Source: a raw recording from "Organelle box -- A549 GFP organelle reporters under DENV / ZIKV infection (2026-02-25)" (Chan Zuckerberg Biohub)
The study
Live A549 human lung adenocarcinoma cells, each well carrying one GFP-tagged organelle marker (EDC4, MAP1LC3B, NCLN, ATP1B3 or GOLGA2), were imaged in 3D every 6 h on a spinning-disk confocal, in two uninfected wells, one Dengue-infected well and one Zika-infected well per marker.

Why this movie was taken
It is one of nine fields from the Zika well (D4) of the ATP1B3 set, part of a systematic collection for comparing organelles across conditions; it was not chosen for what it shows. Left panel: GFP-ATP1B3, a plasma membrane marker, as a maximum projection that may not span the cells' whole depth, with gamma 0.7 and fixed contrast; the brightest parts can saturate. Right panel: label-free phase of the same field, one plane. Scale 0.352 µm per pixel. Four frames, at 0, 6, 12 and 18 h after the first frame; filming began a few hours after virus was added, and the dose is not given. No channel shows which cells are infected. Cells can move, divide or detach unseen between frames. Bleaching, drift and focus are not corrected.

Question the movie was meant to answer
Do the ATP1B3 signal, cell shape and cell number change over 18 h in a Zika-exposed well, and if so, how and when, compared with uninfected and Dengue wells?

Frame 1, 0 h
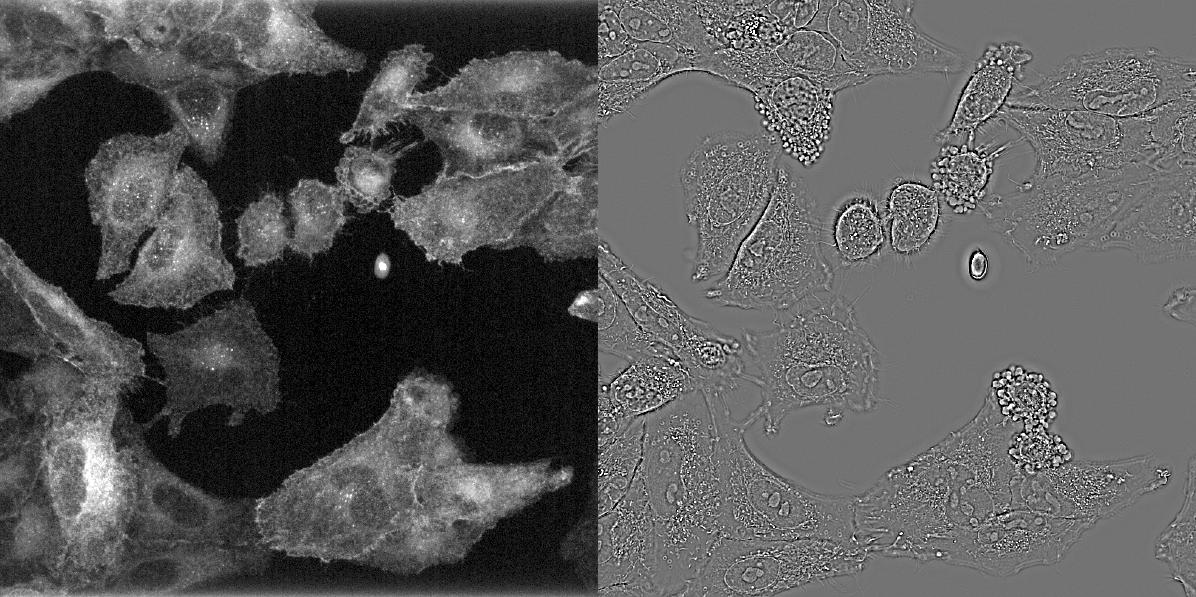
These A549 lung epithelial cells carry GFP on ATP1B3, the β3 subunit of the Na,K-ATPase. From other work, β subunits pair with the catalytic α subunit in the ER and help it mature and reach the plasma membrane, where the pump exports three Na⁺ and imports two K⁺ per ATP, sustaining membrane potential and cell volume. Zika enters by endocytosis and replicates on remodelled ER, the same compartment that makes this pump, so infection could alter ATP1B3 supply, surface shape or survival.

Most cells are still spread and attached in islands with open substrate between them. ATP1B3 covers their surfaces and strengthens along contacts, ruffled edges and fine protrusions; puncta near nuclei are probably Golgi or endosomal pools. Expression varies between cells, one at the lower left being much brighter.

Several cells are already covered in blebs, and ATP1B3 outlines the blebs of one in the upper island, so its marker still follows the membrane as it bulges. Two compact neighbours beside it may be daughters respreading after division, though early detachment is possible. The blebbing could reflect apoptosis, contractile stress or background death; a few hours after virus addition, it cannot be assigned to Zika.

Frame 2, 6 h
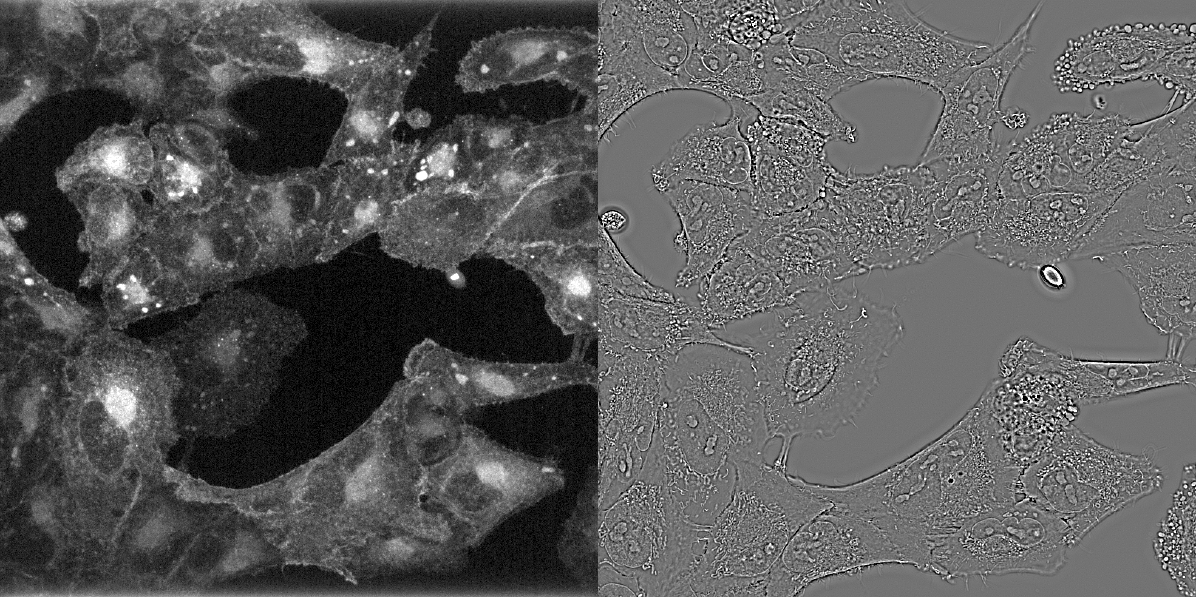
Many cells have gathered ATP1B3 on internal membranes over these 6 h. Signal that was diffuse with fine puncta now forms compact patches beside nuclei, about 28 in the field against 17 at 0 h, and several cells also hold bright bodies a few micrometres wide. The patches are probably Golgi or recycling endosomes, and the large bodies enlarged endosomes, lysosomes or clumped fusion protein. ATP1B3 could be held up during export or internalised faster than it returns. A second Zika field changes the same way, while two uninfected fields with the same tag keep a mostly diffuse haze around nuclei, with few patches. Tag expression or time in culture alone is therefore a poor explanation. Zika replicating on juxtanuclear ER could disturb this traffic, although one well and no infection marker leave the cause open.

The surface pool persists, since contacts and ruffled edges are still labelled. The cells also spread and migrate well: flat cells now bridge the gap where the compact pair and blebbing cell sat. This favours respreading of the pair over detachment, though the blebbing cell's fate was missed. Blebbed material persists in the lower island, and a blebbed elongated cell lies at the upper right. Similar beaded cells occur in uninfected wells, so they are not a sign of infection, and there is no widespread loss of cells.

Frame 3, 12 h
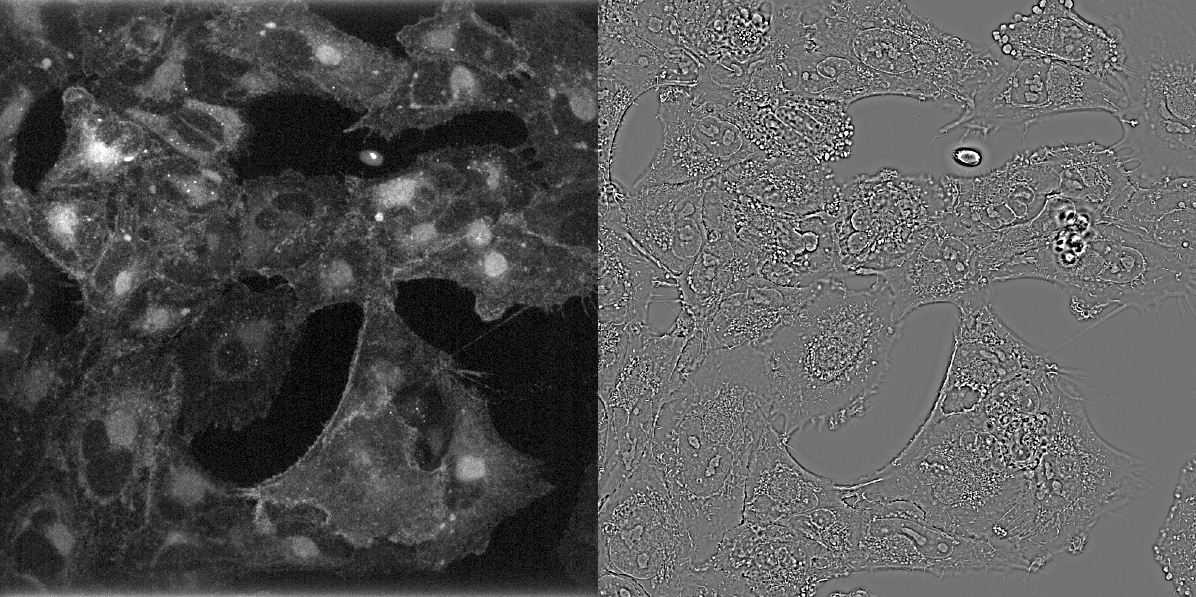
The cells now carry clearly less ATP1B3: typical signal over cells has fallen by a little over 40% since 0 h. Bleaching explains this poorly, because two uninfected fields lost no more than about 10% over the same 12 h and two Dengue fields were also near their starting level. Spreading may thin the membrane signal, but uninfected cells spread too. Reduced synthesis or faster degradation is probable; in other human cells, Zika and Dengue strongly repress host translation (PMC5225315). ATP1B3 still marks contacts, edges and fine protrusions, so the surface pool has not collapsed. Most of the large ATP1B3-rich bodies have gone while the compact patches beside nuclei remain, so the bodies were probably endosomes or lysosomes whose contents were degraded or recycled, although missed depth or cells moving could hide some.

The cells keep migrating: the lower island has extended a neck that joins the upper one, and the elongated cell on its right has left its earlier position. Fine fibres there are probably retraction fibres.

A first hint of abnormal form appears in the upper island, where one dim cell has a crowded, granular centre with smooth rounded bodies, either vacuoles or lobes of a deformed nucleus. A beaded cell at the upper right, probably the one seen at 6 h, remains attached. A new refractile vesicle cluster over the right-hand island could be vacuolation or debris from a dead cell. There is no widespread cell loss.

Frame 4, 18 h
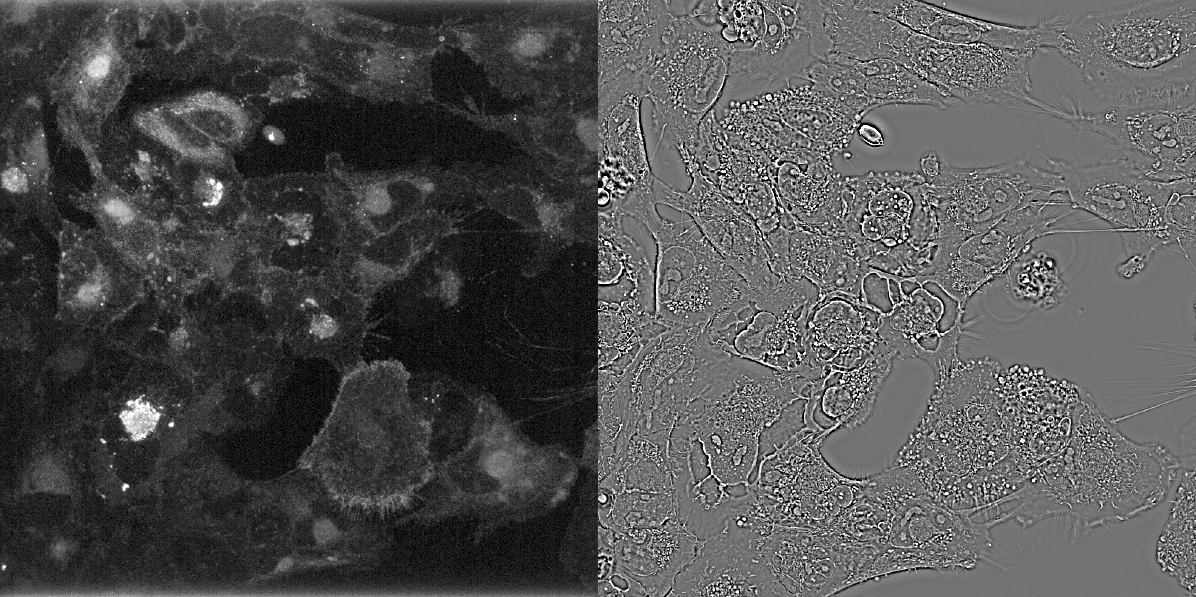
Over these 6 h a subset of cells has reorganised sharply, gathering ATP1B3 into coarse, bright clusters beside or around the nucleus while the rest of the cell stays dim. Typical signal over cells is now nearly 60% below 0 h, whereas uninfected fields have hardly dimmed, so this is loss as well as redistribution. The clustered protein is probably in swollen endosomes, lysosomes or a disrupted Golgi, or held in remodelled ER. Several of these same cells have sharply outlined, rounded central regions in phase, some bordered by clear lobes; these could be large vacuoles, deformed nuclei or retracting cytoplasm. One sits where the cell with rounded bodies lay at 12 h and is probably its continuation. A second Zika field also has coarse clusters and rounded cells, and two uninfected fields have no such clusters or lobed cells. Zika causes ER-derived vacuolation in other cells (PMC6971992), and infected A549 cultures begin to round up about 24 h after infection at a moderate dose (PMC9431523), so a cytopathic effect is the likeliest reading. It is not unique to Zika, as one Dengue field also has a few frothy, dying cells at this time.

Neighbours differ: the paired cells in the upper island keep their form, and one lower-island cell still has a spiky, ATP1B3-lined edge. The neck between islands has shortened, but a thin, dim lamella still joins them, and long fibres on the open substrate probably mark where cells have retracted. A granular rounded body now sits beside the right-hand island, perhaps the 12 h vesicle cluster shed as a dying cell. Most cells remain attached.

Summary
ATP1B3 pairs with the Na,K-ATPase α subunit in the ER and supports its export to the surface, where the pump maintains ion gradients and cell volume. Only assembled α:β complexes leave the ER (PMC8192048), so surface levels depend on synthesis and folding as well as endocytosis and recycling. At 0 h, most A549 cells were spread and carried ATP1B3 over their surfaces, contacts and ruffled edges, with fine internal puncta. A few were blebbed, as some uninfected cells are. By 6 h, many had gathered ATP1B3 into compact patches beside nuclei and some into large bright bodies, probably Golgi or endolysosomal, while the cells spread across gaps. By 12 h, most large bodies had gone, the patches remained and typical signal over cells was down by more than 40%, yet islands still migrated and joined; one cell already looked abnormal. By 18 h, signal was nearly 60% down, a subset held coarse ATP1B3 clusters in otherwise dim cells, and several of these had rounded central regions bordered by clear lobes. Other cells kept normal-looking edges, and most stayed attached. Zika infection is the likeliest cause, but no channel shows which cells are infected.

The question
ATP1B3 changes in two ways. It moves from mainly surface at 0 h to added juxtanuclear patches at 6 and 12 h, then coarse clusters in some cells at 18 h; and it dims at every step. Bleaching is a poor explanation, because a second Zika field dimmed equally while two uninfected fields ended within about 10% of their starting level. Two Dengue fields held near their starting level to 12 h, then fell to roughly 30–40% below it by 18 h, so Dengue looks later and milder. Repressed host translation, known for both viruses (PMC5225315), could contribute. Shape first changes through ordinary spreading and migration; abnormal forms are hinted at by 12 h and clear at 18 h, and were not seen in the two uninfected fields, though one Dengue field had a few frothy, dying cells at 18 h. Cell number shows no obvious collapse: cells cover about 62% of the field at 0 h and 80% at 12 h, then level off, while uninfected fields were still filling in. Spreading, division and immigration cannot be separated. With one well per virus, differences between wells could still contribute.

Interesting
1. ATP1B3 gathers beside nuclei by 6 h, before abnormal shapes become clear at 18 h. Patches rise in both Zika fields and less in the uninfected ones, so I have moderate confidence in a Zika-well effect, but low confidence that the same cells later show damage. Frequent imaging with Golgi, ER and lysosome markers, plus a viral-protein stain at the end, would test it.

2. The clear lobes at 18 h lack a matching bright ATP1B3 rim. Their membranes may be ER-derived, or they may be gaps left by retracting cytoplasm; moderate confidence in the missing rim, low in its origin. ER and membrane dyes, fluid-phase dextran and electron microscopy could distinguish these.

3. At 18 h, a cell in the lower island keeps spiky, ATP1B3-rich edges while neighbours are dim or hold clusters. The difference is clear; its cause could be unequal infection, reporter expression or recent division. Tracking lineages, then staining for viral envelope protein and surface versus total ATP1B3, would separate these explanations.

